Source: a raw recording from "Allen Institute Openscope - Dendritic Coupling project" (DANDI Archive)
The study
Awake, head-fixed mice, free to run on a wheel, watch Gabor sequences and natural movies while two depths of a visual area are imaged together. It asks whether coupling between apical dendrites and cell bodies depends on how well visual input matches predictions.

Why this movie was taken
It is one excerpt of many recordings, not chosen for what it shows, from a session with movies only in their habitual forward direction. Male mouse 631188 (Rbp4-Cre;Camk2a-tTA;Ai93, 137 days), lateromedial visual area. Layer 5 pyramidal neurons express GCaMP6f (brighter when calcium rises). Two-photon; left: nominal depth 0 µm, aimed at apical dendrites; right: 230 µm, aimed at cell bodies. Contrast is fixed but differs between panels; bright cells can ghost at the same spot in the other panel. Motion-corrected and denoised by the authors; three raw frames (10.7 Hz) averaged per frame, about 0.28 s apart, 0 to 44.41 s; brief events are blurred. Scale not recorded. Movies: 'worms' 0.7–9.8 s; 'flower' 10.8–19.8, 20.8–29.8 and 30.8–39.8 s; 'worms' from 40.8 s; 1 s blanks between. Slow running (means up to 6 cm/s) about 15.5–29 s and from about 42 s; otherwise near 0.

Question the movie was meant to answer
How does calcium activity in each plane vary over time, during familiar movies, blanks and running, and how do the two planes relate?

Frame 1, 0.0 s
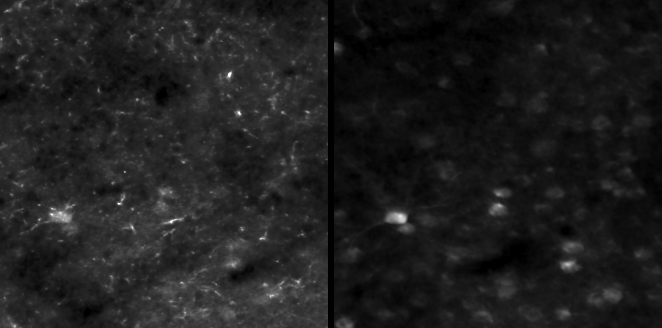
Layer 5 pyramidal neurons link two levels of the cortex. Their cell bodies sit in the deeper plane, where feedforward and local inputs help drive spiking, while their apical tufts branch near the surface, where feedback from other areas arrives. In other work, back-propagating spikes and dendritic calcium or NMDA spikes couple the two compartments. GCaMP6f reports the resulting calcium entry, rising within tens to hundreds of milliseconds and decaying more slowly. The experiment asks how this coupling depends on whether visual input matches prediction; here the movies are familiar and run forward.

At this moment the mouse is nearly still and the first movie is 0.7 s away. Activity looks sparse: one cell body is very bright, with faint processes leaving it, a few neighbours are moderately bright, and most are dim. A single frame cannot separate ongoing spiking from high resting calcium or strong expression. In the superficial plane, thin dendritic segments and small bright spots stand out from diffuse neuropil, probably mostly tuft branches. Its rounded patches match the brightest cell bodies in position, so they are probably ghosts rather than dendritic activity. The elongated dark gap among the cell bodies is probably a blood vessel, which lacks the indicator.

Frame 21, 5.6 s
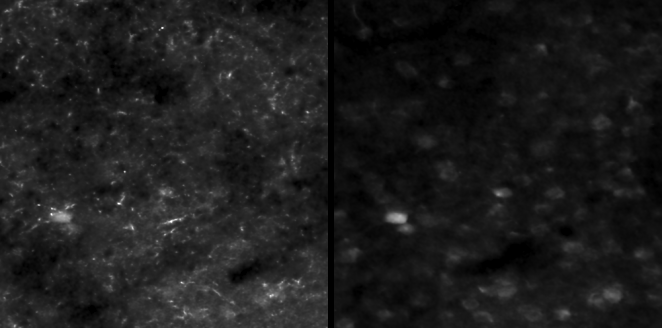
The brightest layer 5 neuron probably fires a burst that starts just before the movie. Its cell body is already brightening at 0.3 s, in the blank, and reaches the display limit by 0.6–0.8 s, when calcium signal fills several dendrites radiating through the deeper plane, as expected if spikes invade them. The dendrites have mostly faded by 2.0 s, while the soma stays near the limit until about 3 s and then dims gradually to 5.6 s. Thin branches clear calcium faster because they have more membrane per volume; continued weaker firing could also prolong the somatic signal. Since the rise precedes movie onset at 0.7 s, the film cannot have triggered it, though it may have prolonged it. No superficial branch outside the ghost flares strongly with it. In V1, about 40% of layer 5 somatic calcium events fade on the way to the tuft [PMC6974354], so such a somatic event is not unusual.

Other neurons act on their own schedules: the lower cell of the central pair and two cells beyond the vessel lose their initial brightness, while two others brighten near 3.6 s and then fade. The superficial patch follows the brightest soma up and down, supporting the ghost reading. Two bright superficial spots are gone by 0.8 s and others appear by 4.7 s, suggesting local, brief calcium events in dendrites, with no abrupt plane-wide change.

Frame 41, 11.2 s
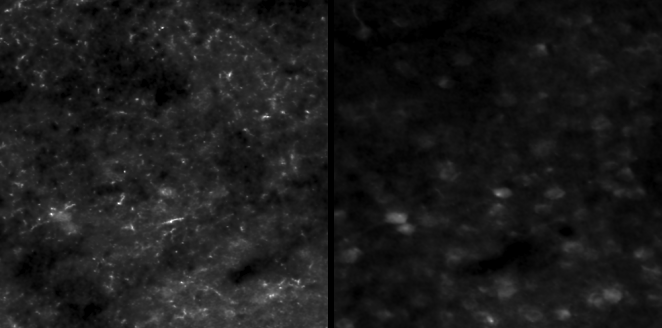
Layer 5 activity stays sparse and unsynchronised through the end of 'worms', the blank and the start of 'flower'. A small profile at the vessel edge, probably the edge of a soma or a thick dendrite, flashes around 6.1 s and is dim again by 7.5 s, when a cell body above it brightens and then fades by 8.4 s. Each rise is consistent with a short spike burst whose calcium is cleared within about a second.

The brightest neuron, by contrast, dims gradually throughout. GCaMP6f normally decays much faster, so tapering firing or unusually slow calcium clearance in this cell is more likely than the tail of one burst. Its superficial ghost fades too, while the thin branches beside it stay bright, so those are probably real tuft dendrites.

No cell body flares as 'worms' ends. The diffuse superficial signal, however, creeps up during the blank and falls across the whole plane within half a second of 'flower' onset. Summed tuft calcium could do this, but so could stray light from the screen. A deep cell below the vessel peaks at 10.9–11.2 s, having begun to rise in the frame that spans 'flower' onset, and a short superficial segment is bright by 11.2 s; one coincidence shows neither a visual response nor coupling.

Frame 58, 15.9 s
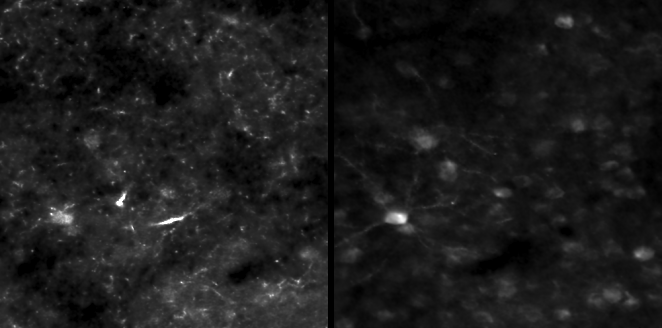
After about three quiet seconds, several layer 5 neurons become active within two seconds of each other, probably firing spike bursts. A cell at the edge of the deep plane begins to brighten at 14.2 s and peaks at 14.5–14.8 s; a superficial spot just above its ghost flashes at 14.5 s and is nearly gone at 14.8 s, while the soma fades over the next second. A cell above the brightest neuron follows and peaks at 15.4 s. The brightest neuron, dimming until then, starts to rise at 15.4 s and flares from 15.6 s, when calcium signal fills its radiating dendrites again and other somata also brighten.

Two elongated superficial segments become intense at 15.6 s, in step with this flare. No bright soma lies at their matching deep positions, so they are probably real dendrites rather than ghosts, and the flaring neuron's tuft is the best candidate. They did not respond to its flare near 0.8 s, so if they are its branches, tuft calcium accompanies only some of its bursts. No visible connection proves the link, and the frames are too slow to show which compartment led. Another superficial segment had flared at 15.1 s and faded.

Running starts around 15.5 s, after the first cells brighten. Rising arousal or film content could contribute; the 'flower' repeats offer a test.

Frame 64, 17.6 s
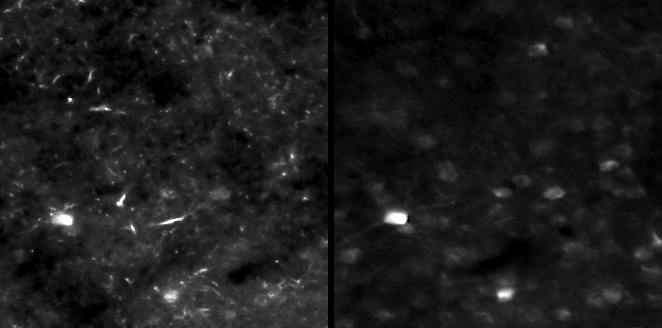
The layer 5 neurons keep becoming active one after another rather than together. The brightest neuron's calcium climbs until about 17.0 s, suggesting continued firing rather than one burst; its soma stays bright at the display limit while its dendrites dim by 17.6 s, as in the first event. A cell beyond the central pair peaks at 16.5 s, a neighbour above the brightest neuron at about 16.8 s, and a cell below the vessel at 17.3 s. As these fade, two others brighten.

The two superficial dendrites stay close to the display limit until about 17 s and then fall, starting in the same second as the deep dendrites, so calcium entry there probably continues or repeats with the neuron's firing. Short tuft segments also flare at 17.0 s alongside the cell below the vessel, outside its ghost. They could be its own branches, but other segments light up at 17.3–17.6 s with no obvious somatic partner.

The mouse is now running, so arousal may favour this activity, but the staggered timing argues against one common trigger.

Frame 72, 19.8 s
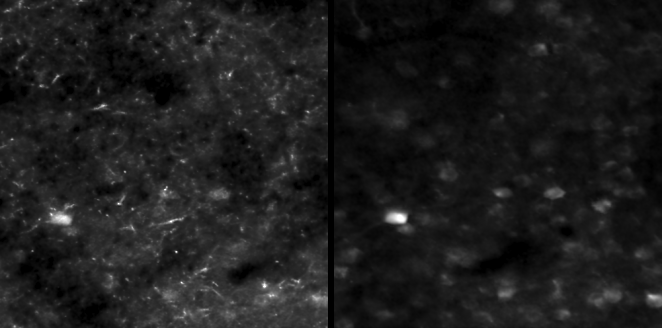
Two more layer 5 neurons probably fire strong bursts, while the wave of activity that began around 15 s subsides. At 17.9 s a cell body above the small dark gap brightens, and calcium signal fills dendrites radiating from it; a cell far above it flares in the same frame, dips and brightens again at 18.7 s. The first cell's dendrites have largely faded by 18.4 s, but its soma takes until about 19.6 s, the same fast-branch, slow-soma pattern as in the brightest neuron, as expected if spikes invade thinner, faster-clearing dendrites. A small cell just below it flashes at 17.9 s.

In the superficial plane, a short segment and a separate cluster of spots peak in that same frame, then drop by 18.4 s. They lie away from the soma's ghost, so they are probably real tuft signals, but whose is unknown. The two long-lived segments fade within about a second, while the brightest neuron's soma stays near the display limit before dimming. This is compatible with a shared source whose thin branches clear first, but does not show one.

Running continues through this decline, so running alone does not sustain high activity. By 19.8 s, as 'flower' ends, two other deep cells and a thin process have brightened; one, at the plane's edge, was already rising at 19.6 s, before the screen went blank.

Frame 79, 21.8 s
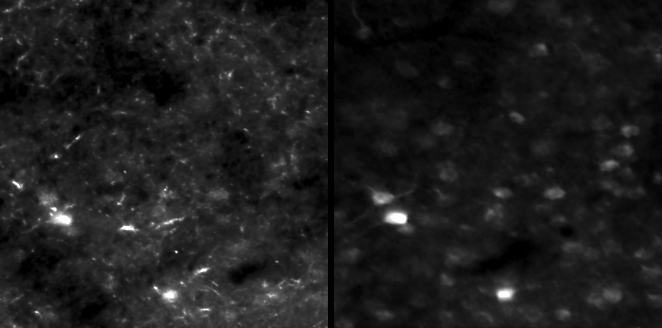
Layer 5 firing probably passes from one small group of neurons to another as the screen goes blank and 'flower' restarts at 20.8 s. Around the film's end, a cell at the plane's edge, one near the vessel's lower end, one beside the small dark gap and an upper cell peak nearly together at 20.1–20.4 s, and a further cell joins at 20.4 s. The edge cell had begun before the blank, so closing scenes as well as screen offset could drive the group. Most have fallen well below their peaks by 21.2 s.

The brightest neuron then climbs again, slightly at 20.4 s and back to the display limit by 20.9 s, with little filling of its dendrites and no flare in the two long superficial segments seen at 15.6 s. Since it starts slightly before onset, this is not clearly a visual response.

The cell below the vessel flares by 21.5 s, and the same short superficial segments that lit up with it at 17.0 s do so again, which strengthens the case for one neuron. A weak rise in this cell also followed the first 'flower' onset, at 11.7 s, hinting at a visual response of variable strength. It is not the cell that peaked at 10.9 s.

By 21.8 s, the brightest neuron's upper neighbour lights up with its dendrites. Distant superficial segments brighten from 21.5 s, as its soma begins to rise, so they could be its tuft or belong to other neurons.

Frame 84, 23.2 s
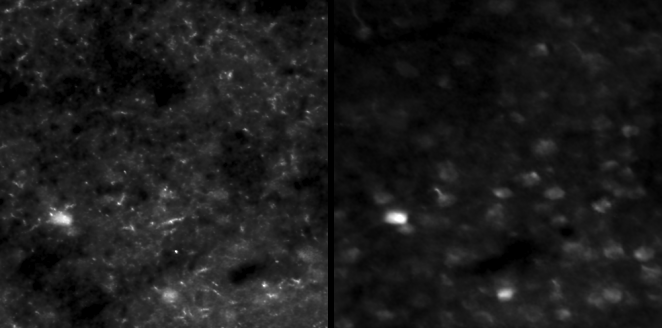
The layer 5 neurons keep handing activity on one at a time, each probably firing a short burst while 'flower' and running continue. A cell above the vessel peaks at 22.1 s. One below the small dark gap flares with a looped process at 22.3–22.6 s and a cell at the plane's edge peaks at 22.6 s. Two more brighten at 22.9 s and others at 23.2 s, mostly as earlier ones fade. Such a staggered sequence could reflect different film preferences or spontaneous firing.

The brightest neuron's upper neighbour loses its dendritic signal by about 22.3 s, before its soma has fully dimmed. The distant superficial segments fade over the same half second, following its whole course, so a shared source is plausible.

The cell below the vessel dims a little, then returns to the display limit at 22.6 s as the short superficial segments around its ghost brighten again. With the pairings at 17.0 and 21.5 s, the same segments have now followed this soma three times, strong though untraced evidence for one neuron. Another superficial segment peaks alongside the edge cell, but laterally offset, so their link is only a guess.

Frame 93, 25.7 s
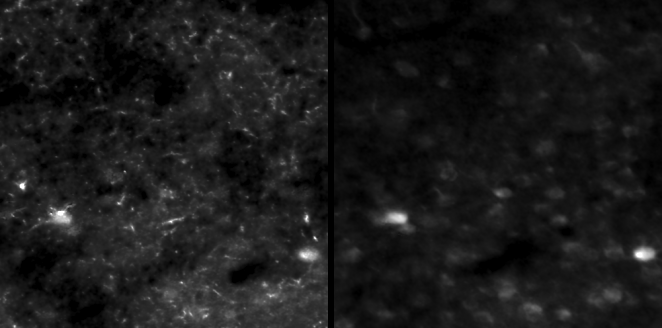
One layer 5 neuron breaks the pattern of brief bursts and probably fires repeatedly. This cell, near the deep plane's edge beyond the small dark gap, is the one that opened the first wave at 14.5 s. It rises at 23.5 s, peaks near 24.0 s, dims only partly by 25.4 s, then brightens again at 25.7 s. The superficial spot just above its ghost that flashed at 14.5 s flares with the first rise, is largely gone by 24.6 s and returns with the second. Being outside the ghost and repeating on all three of the cell's events, it is probably its own tuft or apical branch, the clearest sign of coupling so far, though order and direction cannot be resolved.

Others still fire briefly: an upper cell peaks at 24.0 s, one beside the small dark gap at 24.6 s, and one below the vessel at 25.1 s, with thin superficial segments at its matching position. Superficial spots scattered far apart also flare around 24.0 s, without a clear somatic partner for each.

At 25.4–25.7 s, signal rises in a process or neighbouring profile beside the brightest neuron, and a distant superficial spot flares, but this soma keeps dimming. That points to local or unrelated activity rather than a new burst of the brightest neuron.

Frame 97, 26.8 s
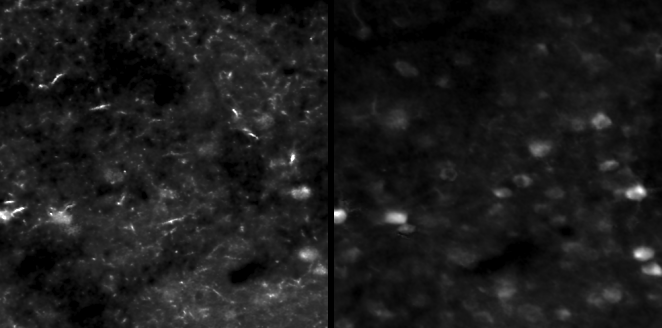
The layer 5 population now shifts from mostly sequential bursts to overlapping activity. The repeatedly active cell beyond the small dark gap peaks at 26.0 s and dims; its superficial spot is nearly gone by 26.5 s, so it cleared before the soma, strengthening the case for a shared neuron.

Other neurons then probably fire in close succession: the cell beyond the central pair and one at the opposite edge by 26.3 s, two more edge cells by 26.5 s, and two upper cells by 26.8 s. Superficial branches flare around the opposite-edge cell's ghost as it brightens. At 26.8 s separate segments light up on either side of an upper cell's ghost, and others flank a weakly brightening soma across the plane. Several near-simultaneous pairings suggest coupled tuft and somatic activity, although none is traced.

Shared film drive, arousal or local recurrent excitation could each explain this clustering. Film drive gains support because the cell beyond the central pair and another toward the edge also peaked 5.6–5.9 s into the first showing, at 16.5 s. The strong edge and opposite-edge cells were silent then, so any film response varies between showings; both episodes came during running.

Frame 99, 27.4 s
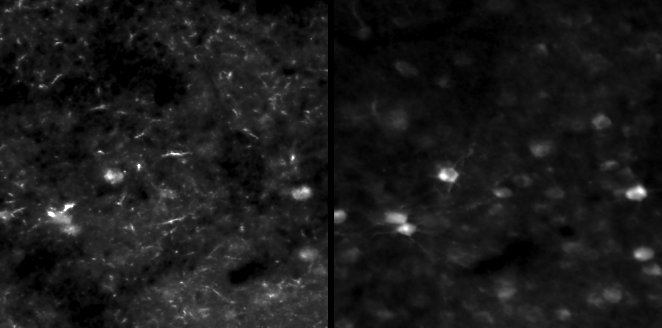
Two more layer 5 neurons probably fire strong bursts as the overlapping activity moves through the population. A cell with a dark, indicator-poor nucleus and the lower cell of a touching pair both brighten slightly at 27.1 s and strongly by 27.4 s, when calcium signal extends into dendrites radiating from each, consistent with spikes invading them.

Superficial segments follow the same course. Beside the first cell's ghost, a small spot is already bright at 27.1 s, and a separate elongated segment strengthens by 27.4 s. Next to the pair's ghosts, a branch becomes intense as the lower cell rises but the upper cell dims, so it fits the lower cell better. These look like two more coupled tuft–soma events, still untraced and too close in time to order.

Meanwhile the upper cell and the opposite-edge cell dim, and the segments near their ghosts fade too. Activity is being redistributed during continued running, not rising everywhere, which argues against a uniform arousal effect.

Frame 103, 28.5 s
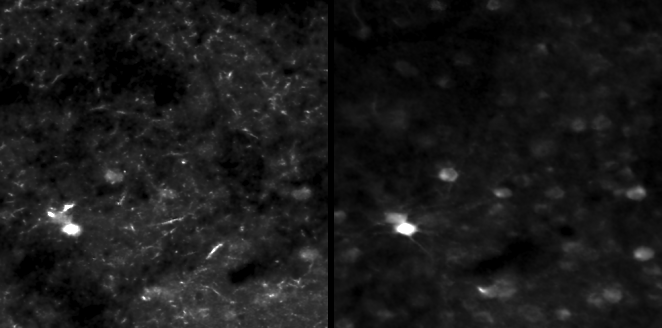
One layer 5 neuron now dominates, probably through sustained firing while its neighbours recover. The lower cell of the touching pair climbs to the display limit by 27.9 s and stays there through 28.5 s, with its radiating dendrites still filled. The superficial branch beside its ghost also stays intense, at its own display limit, strengthening the coupling interpretation and suggesting continued calcium entry there. The branch was already intense at 27.4 s while the soma was rising, but this does not show that the tuft led, since a larger soma accumulates calcium more slowly.

The dark-nucleus cell behaves differently: its superficial spot and elongated segment mostly fade by 27.9 s, while its soma dims more gradually, again consistent with faster clearance in thin branches.

A distant superficial cluster flashes at 27.9 s and is nearly gone by 28.5 s, with no soma brightening directly beneath it. At 28.5 s a small profile flares against the cell below the vessel, near superficial spots that could partly be its ghost. A separate superficial dendrite flares in the same frame; nothing brightens beneath it, so the small profile's neuron is a candidate source, but an untraced one.

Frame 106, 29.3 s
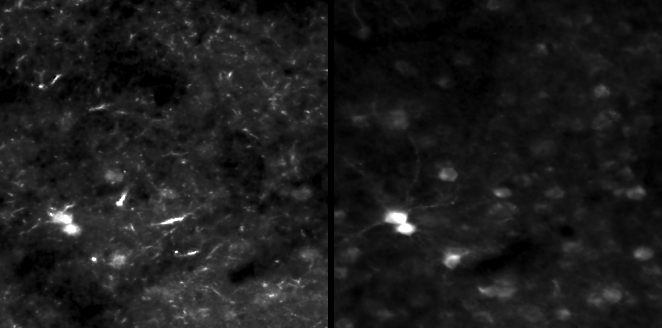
The brightest neuron, the upper cell of the touching pair, now probably fires another strong burst. It stays moderate until 28.8 s, jumps at 29.0 s and reaches the display limit by 29.3 s, when calcium signal extends along several long, thin, beaded dendrites. The lower cell's soma remains bright while its process fades. The superficial branch paired with the lower cell also drops by 29.0 s, just as the upper cell rises, supporting the earlier assignment.

The two elongated superficial segments that flared with the brightest neuron at 15.6 s flare again at 29.0 and 29.3 s, in step with its soma. Having followed two of its bursts and stayed dark in between, they are probably its tuft. They stayed dark in its weaker-filling rise near 20.9 s and its flare near 0.8 s. In V1, tuft events almost always have a somatic partner, whereas many somatic events fade before the tuft [PMC6974354], so this one-sided pattern is expected.

A soma at the vessel edge rises over the same frames and its signal extends into a process; a small spot and a thin segment flanking its ghost are candidates for its branches. None is traced.

Running is ending around now, so these bursts do not need sustained locomotion, though lingering arousal could contribute.

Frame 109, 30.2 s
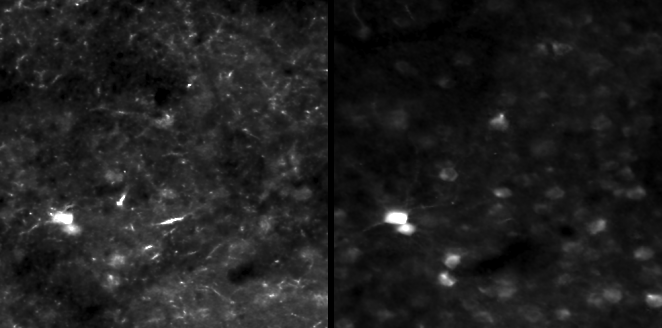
The group of layer 5 neurons that fired around the first 'flower' ending fires again. Soon after the screen goes blank at 29.8 s, the vessel-end, upper, gap-side and edge cells all begin to brighten at 29.9 s and are clear by 30.2 s, at the same positions as at 20.1 s. No such group appeared when 'worms' ended. So several cells firing together at the same film time suggests a response to the closing of 'flower' or its offset, now without running rather than during it. The diffuse superficial signal also rises across the plane from about 29.5 to 30.2 s, as it did around 20 s, which could be summed tuft calcium or stray screen light.

The brightest neuron stays at the display limit while its dendrites fade after 29.6 s and the lower cell of the touching pair dims. The two elongated superficial segments also stay bright through 29.9 s, favouring the brightest neuron as their source. The vessel-edge soma's flanking spot and segment largely fade by 29.9 s, before its soma, fitting their earlier assignment. Short superficial segments brighten with the blank-active group but are offset from the ghosts, so their owner is a guess.

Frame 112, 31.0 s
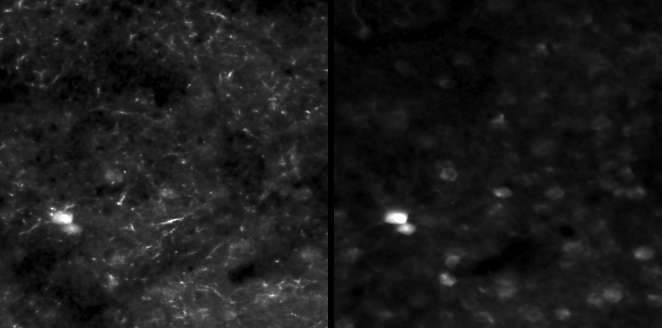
The layer 5 neurons that became active in the blank probably fired only briefly. The gap-side and plane-edge cells dim sharply by 30.4 s. The upper cell follows, and the vessel-end cell dims to about half by 30.7 s and lingers past the restart of 'flower' at 30.8 s. This short course, in the same cells as after the previous showing, fits a response to the film's closing or offset better than chance bursts, though two occurrences cannot settle it. The short superficial segments that rose with the group drop by 30.4–30.7 s, before the vessel-end soma, making a shared neuron more plausible despite their offset. The diffuse superficial signal falls back too as 'flower' returns.

The brightest neuron begins to dim only slightly, while its two candidate tuft segments decline steadily, as expected if firing tapers and thinner branches clear calcium first. Their assignment remains plausible but untraced.

A distant superficial dendrite is faintly active at 30.7 s and stronger at 31.0 s, with no clear deep partner. Its rise starts before the movie, so it is not simply an onset response. No cell body has yet clearly responded.

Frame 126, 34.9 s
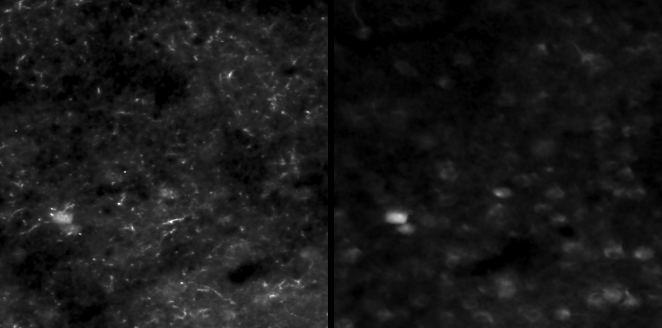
Without running, the layer 5 neurons fall back to sparse, sequential activity, and most probably fire only brief bursts. The cell with the indicator-poor nucleus flares by 31.6 s, about 0.8 s after 'flower' onset, and is weaker by 32.4 s. The cell below the vessel rises weakly in the same frame. It also rose 0.7–0.9 s after the first two onsets, weakly at 11.7 s and strongly at 21.5 s, so a visual response of variable strength is plausible. The vessel-end cell left over from the blank simply fades.

At 32.4 s the vessel-edge soma that burst at 29.3–29.6 s brightens again, together with a small cell just above the dark gap. These are neighbours of the blank-active vessel-end and gap-side cells, not the same cells, which stay quiet. A superficial dendrite flares at 32.1–32.4 s and is dim by 33.0 s, without a strong somatic partner.

A small profile with its process brightens around 33.2–33.5 s. The same profile brightened at 13.4 and 23.2 s, about 2.5 s into each earlier showing, which favours film drive. The small gap cell fires again at 34.1 s and other dim cells by 34.9 s. The brightest neuron fades throughout, probably as firing tapers or calcium clears slowly.

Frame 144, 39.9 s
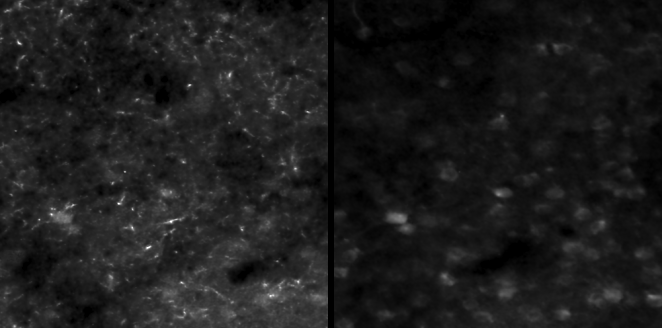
The layer 5 population repeats two features of the earlier 'flower' showings in the same cells, now without running, which favours film content over locomotion. At 36.3–36.6 s, 5.5–5.9 s after onset, an edge neuron flares with signal in radiating processes, joined by opposite-edge, upper and central cells. The edge and opposite-edge cells also fired 6.0–6.3 s into the second showing, and the cell beyond the central pair has now peaked 5.5–5.8 s into all three. Responses are weaker in this cell each time, so the timing repeats better than the size.

Superficial spots above the edge cell's ghost, and segments near the opposite-edge cell's position, light up then, as they did near 26.5 s, and are gone by 37.4 s, while the edge soma fades until about 39 s. This again suggests coupled tuft calcium clearing before somatic calcium. At 38.3 s superficial spots flank a brightening gap-side cell's position; others lack a clear partner.

By 39.9 s, just after the blank begins, the vessel-end, gap-side, upper and edge cells start to rise, the same group as at 20.1 and 30.2 s. This strengthens a film-locked response, but so early a rise may reflect the closing scenes rather than offset.

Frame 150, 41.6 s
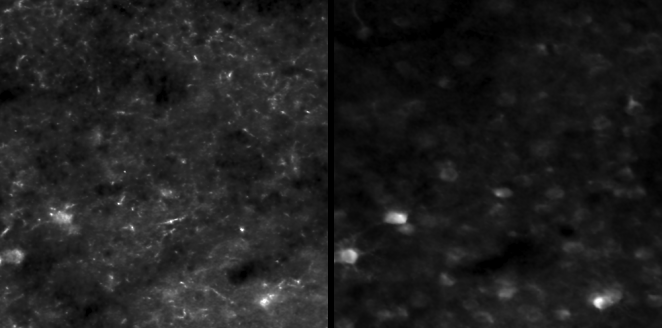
Layer 5 neurons peak together around the third 'flower' ending, the third time for the same group, which makes a film-locked response independent of running likely. At 40.2 s the vessel-end, gap-side, upper and edge cells are brightest, about 0.4 s after screen offset, and have fallen to half or less by 40.8 s. Either offset or the closing scenes could drive them. Diffuse superficial signal rises across the plane between about 39.4 and 40.2 s and stays raised into 'worms'; summed tuft calcium or stray screen light could cause this. A short superficial segment offset from the vessel-end cell's ghost fades by 40.5 s, before that soma, again fitting a shared neuron. The dark-nucleus cell peaks separately at 40.5 s.

The brightest neuron then climbs from 40.8 to 41.1 s as 'worms' restarts. Its first flare began before 'worms' onset and another rise straddled a 'flower' onset, so this is weak support for an onset response. Its processes brighten only faintly and its two candidate tuft segments stay dark, probably reflecting weaker firing that does not engage the tuft.

By 41.6 s, another edge cell probably bursts, filling its radiating dendrites; a thin superficial segment just outside its ghost brightens too, hinting at coupling. A cell pair below the vessel also brightens, before running begins.

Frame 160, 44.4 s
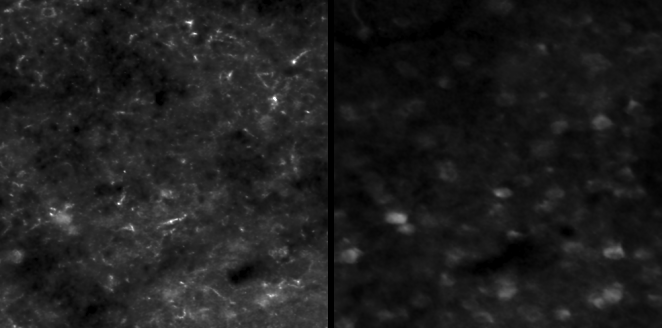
Running resumes around 42 s, but layer 5 activity is handed between cells rather than rising everywhere, again arguing against a uniform arousal effect. The edge neuron peaks at 41.9 s and keeps most of its calcium at 42.2 s, then its soma fades over the next second or so. The thin superficial segment beside its ghost is largely gone by 42.5–42.7 s, supporting a shared neuron. An opposite-edge cell also peaks at 41.9 s and a small cell flashes at 43.0 s.

By 43.6 s, an upper cell probably fires a burst, and a cell across the plane brightens more weakly. The same upper cell peaked 2.9 s into the first 'worms' showing and does so again 2.8 s into this one, which suggests film drive; its partner at that first peak stays silent, and the upper cell also fired during 'flower' at 27.1 s. Superficial spots above its ghost flare with it, suggesting coupling. Yet one stays bright at 44.4 s while the soma dims, and two other segments lighting up now also flared at 26.0 s, before that cell's 27.1 s event, so some of this calcium may be local or belong to another neuron.

The brightest neuron declines slowly. At 44.4 s a cell beyond the vessel brightens; the speckled superficial patch at its matching position could be partly ghost.

